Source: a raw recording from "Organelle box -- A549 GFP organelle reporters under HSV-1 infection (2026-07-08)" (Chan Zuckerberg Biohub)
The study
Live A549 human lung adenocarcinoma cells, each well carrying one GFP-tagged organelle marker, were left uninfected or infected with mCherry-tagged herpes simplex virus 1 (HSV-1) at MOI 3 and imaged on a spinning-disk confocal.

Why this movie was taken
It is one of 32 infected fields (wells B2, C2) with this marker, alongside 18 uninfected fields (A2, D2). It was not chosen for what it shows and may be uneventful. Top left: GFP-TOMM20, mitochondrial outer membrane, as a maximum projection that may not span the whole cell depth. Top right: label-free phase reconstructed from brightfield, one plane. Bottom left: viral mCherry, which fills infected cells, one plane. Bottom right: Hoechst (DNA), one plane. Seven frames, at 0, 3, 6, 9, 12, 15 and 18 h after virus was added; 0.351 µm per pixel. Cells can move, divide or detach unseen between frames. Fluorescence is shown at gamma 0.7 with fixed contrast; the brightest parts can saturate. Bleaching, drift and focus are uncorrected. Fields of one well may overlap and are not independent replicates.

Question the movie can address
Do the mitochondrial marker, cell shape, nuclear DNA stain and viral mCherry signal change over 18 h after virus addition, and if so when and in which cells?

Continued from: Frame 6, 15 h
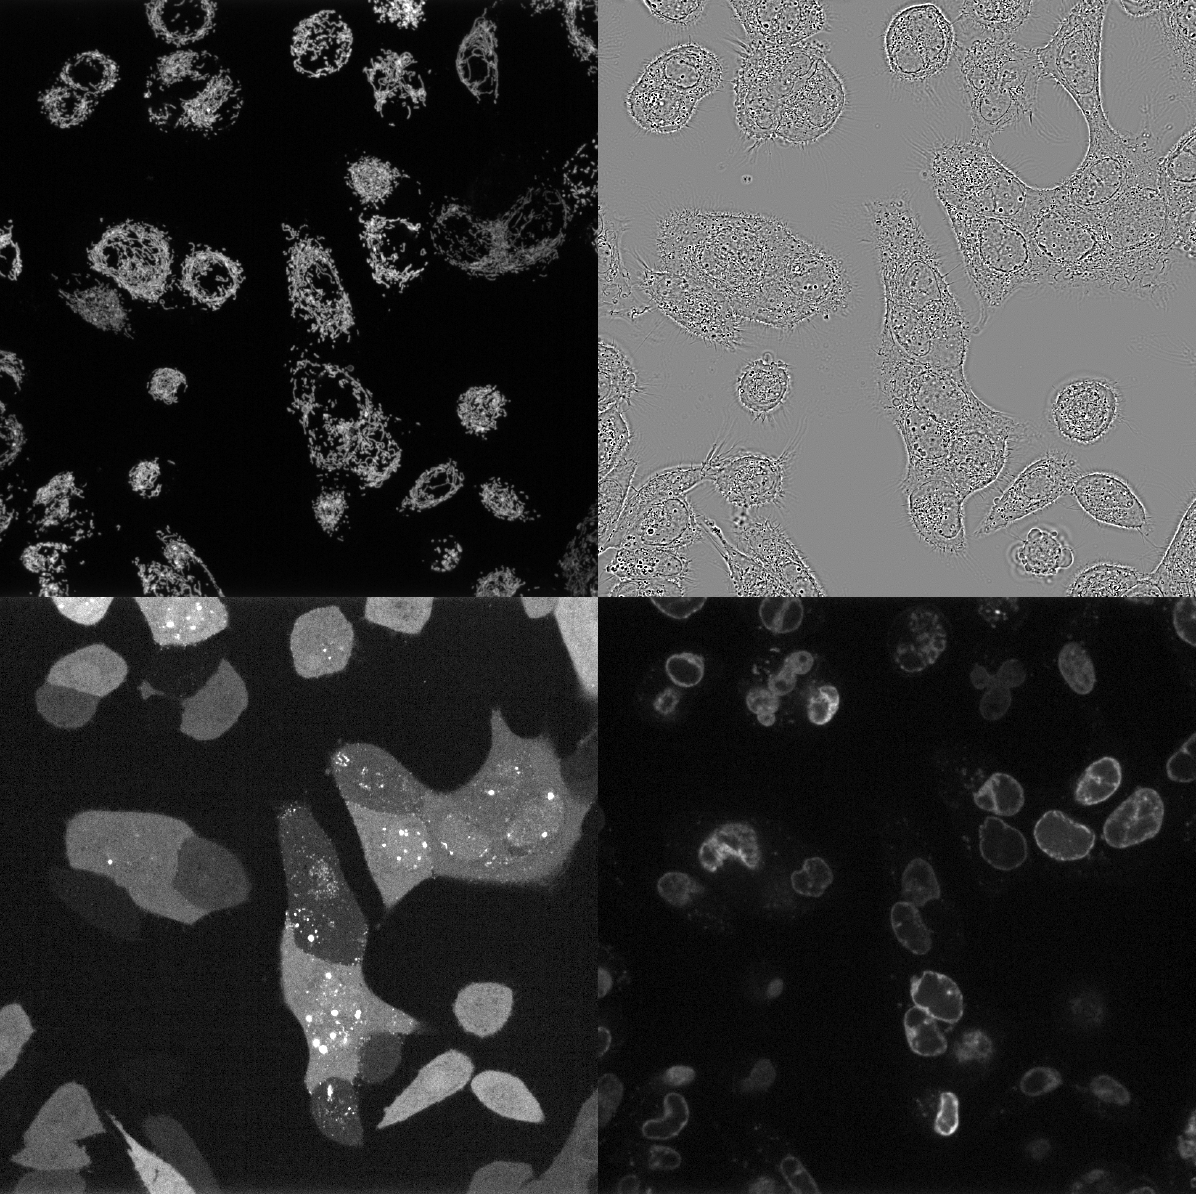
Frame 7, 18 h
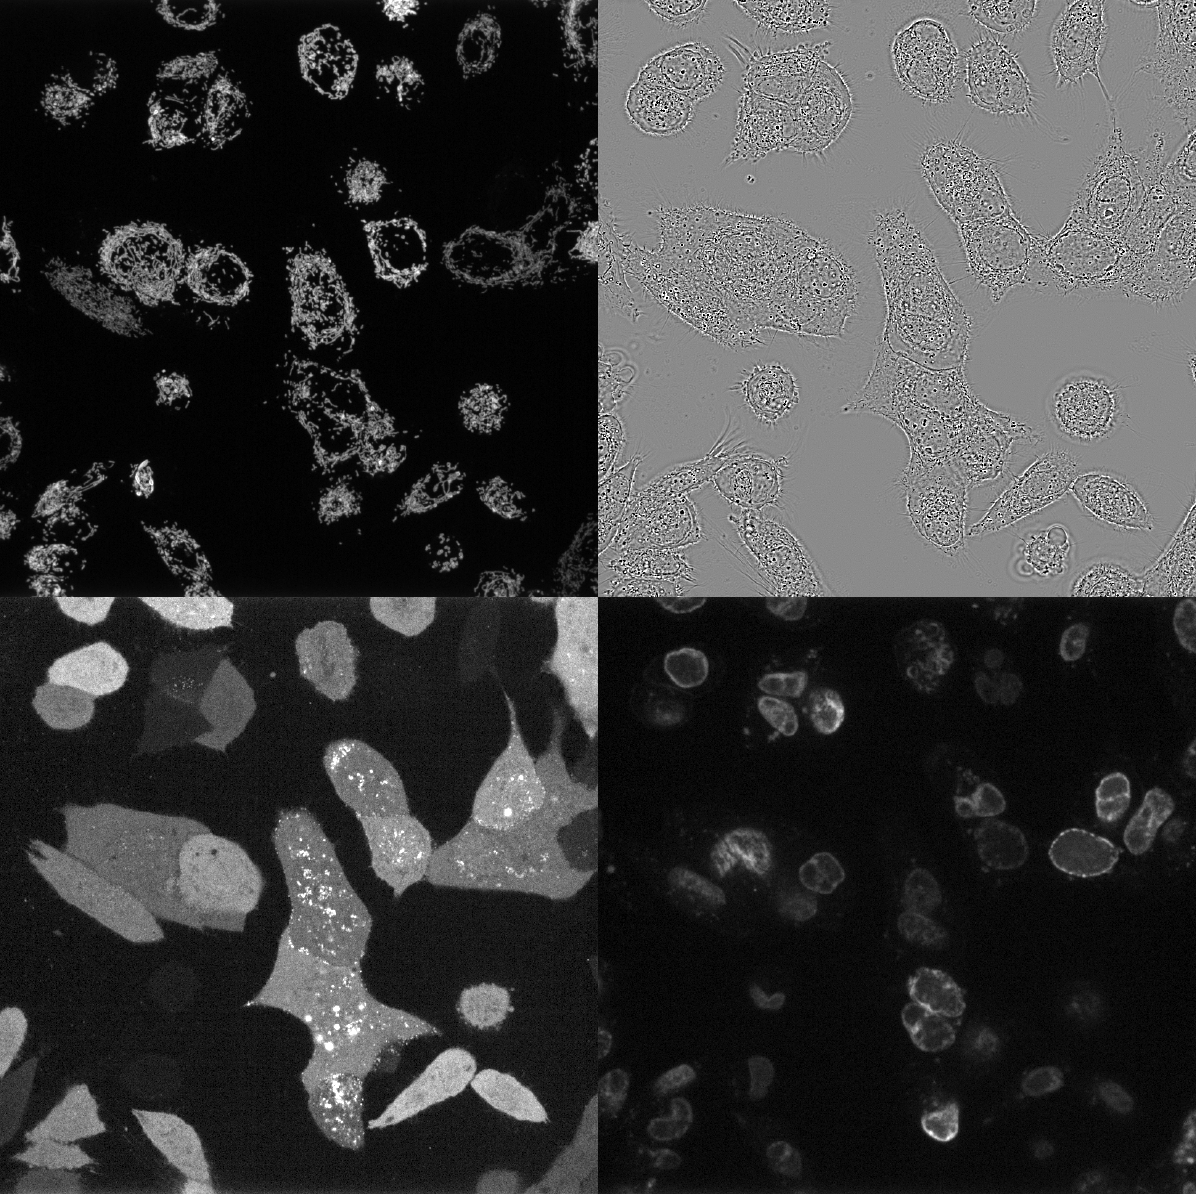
HSV-1 expression is now reaching the last responders, while early cells remain attached and mostly retain mCherry. The elongated outline above the angular one and both neighbours of the giant cell have brightened strongly; one neighbour now outshines the giant cell, whose own signal has stopped rising. Several formerly dark cells are faintly positive.

The most telling is a spindle at the upper right. Dark at 15 h with long looping mitochondria, it now shows faint mCherry, has contracted to a thin tether and holds a compact network with shorter pieces. Remodelling can thus accompany weak expression, though rounding alone could compact it. The giant cell keeps many tubules, so fragmentation is not uniform. At the lower left, a barely positive cell has collapsed part of its mitochondria into bright clumps, probably a sign of severe stress.

At the right, a positive cell has contracted into a teardrop with a sharp mCherry edge, so it is separate from the fused pair beneath. One enlarged nucleus there has a thin, beaded DNA rim, supporting chromatin displacement by replication compartments. mCherry puncta have multiplied, especially in the elongated outline. The blebbing cell at the lower right is still dark and its mitochondria are now sparse dots; because they were short at 0 h, infection need not explain it.

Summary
HSV-1 probably took over this A549 sheet cell by cell, altering shape, gene expression, nuclei and mitochondria. From other work, capsids deliver DNA to nuclei, where viral genes are expressed in a cascade and replication compartments displace and smooth host chromatin (PMC6832731). At 0 h the cells were spread and one was in mitosis; it had apparently divided by 3 h. By 6 h many cells had contracted and a cluster had rounded, with mCherry at most a trace in a few spread cells. Their mitochondria had drawn into perinuclear cages of longer tubules. Viral mCherry became clear in a minority by 9 h, including most rounded cells, then reached most cells by 15 h, with late responders at 18 h. At least one pair of neighbours fused: they shared mCherry at 9 h and mitochondrial label by 12 h. A few nuclei had brighter DNA rims at 9 h; from 12 h rims around dim interiors became clear and widespread. Mitochondria shortened again in many positive cells, though the giant cell kept tubules. Most early positive cells stayed attached at 18 h, without widespread lysis.

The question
Yes: all four signals change, and their order is clear at 3 h resolution. Contraction comes by 6 h, clear mCherry by 9 h in the giant cell, the right-hand outline and the lower-right cluster, then chromatin margination and mitochondrial shortening, clearest at 12–18 h. Cell cover fell from 87% to 63%, and fell likewise in two other infected fields, while two uninfected fields closed to 100%, kept dividing and showed no mCherry, so imaging stress alone is excluded. The best within-cell evidence is the giant cell's neighbour, which gained mCherry and a DNA rim as its long tubules shortened between 12 and 15 h. Mitochondria are less simple: in all three infected fields free tubule ends fell by 15–25% by 6 h, then returned by 18 h to about their starting level, no higher than in uninfected cells. Fragmentation is therefore relative to an elongated phase. Published work is also split, reporting fragmentation in human cells and hyperfusion in mouse cells (PMC8609356). Hoechst dims without virus too, by about a third, so overall intensity is a poor readout. One blebbing cell had short mitochondria at 0 h and never gained mCherry.

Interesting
1. mCherry puncta enlarge and multiply in the angular and elongated outlines, yet the lower-right spindles stay nearly smooth despite strong diffuse signal. Expression level alone therefore does not explain them. They could be viral protein assemblies or mCherry held in lysosomes. I am confident of the difference, not its cause. Capsid and LAMP1 staining, or correlative electron microscopy, would test this.

2. A TOMM20-GFP cell and a neighbour almost without GFP come to share even mCherry at 9 h, and labelled mitochondria around both nuclei from 12 h as the donor's dim. Fusion is the best explanation; confidence is fairly high. The elongated outline (two nuclei from 12 h, one mitochondrial mass from 15 h) and the angular outline (two nuclei at 9 h) are probable further cases. Cell fusion is considered rare in HSV-1 infection, except with syncytial mutants (PMC5962101). Frequent imaging with a membrane marker, and the strain's glycoprotein sequences, would test it.

3. Rounding precedes detectable mCherry in the same cells, and one later re-spreads into a positive spindle, so the early effect may be partly reversible. I am confident of the sequence and that uninfected wells lack it. Whether viral expression or something else in the inoculum causes it is open; UV-inactivated virus and an immediate-early reporter would test this.

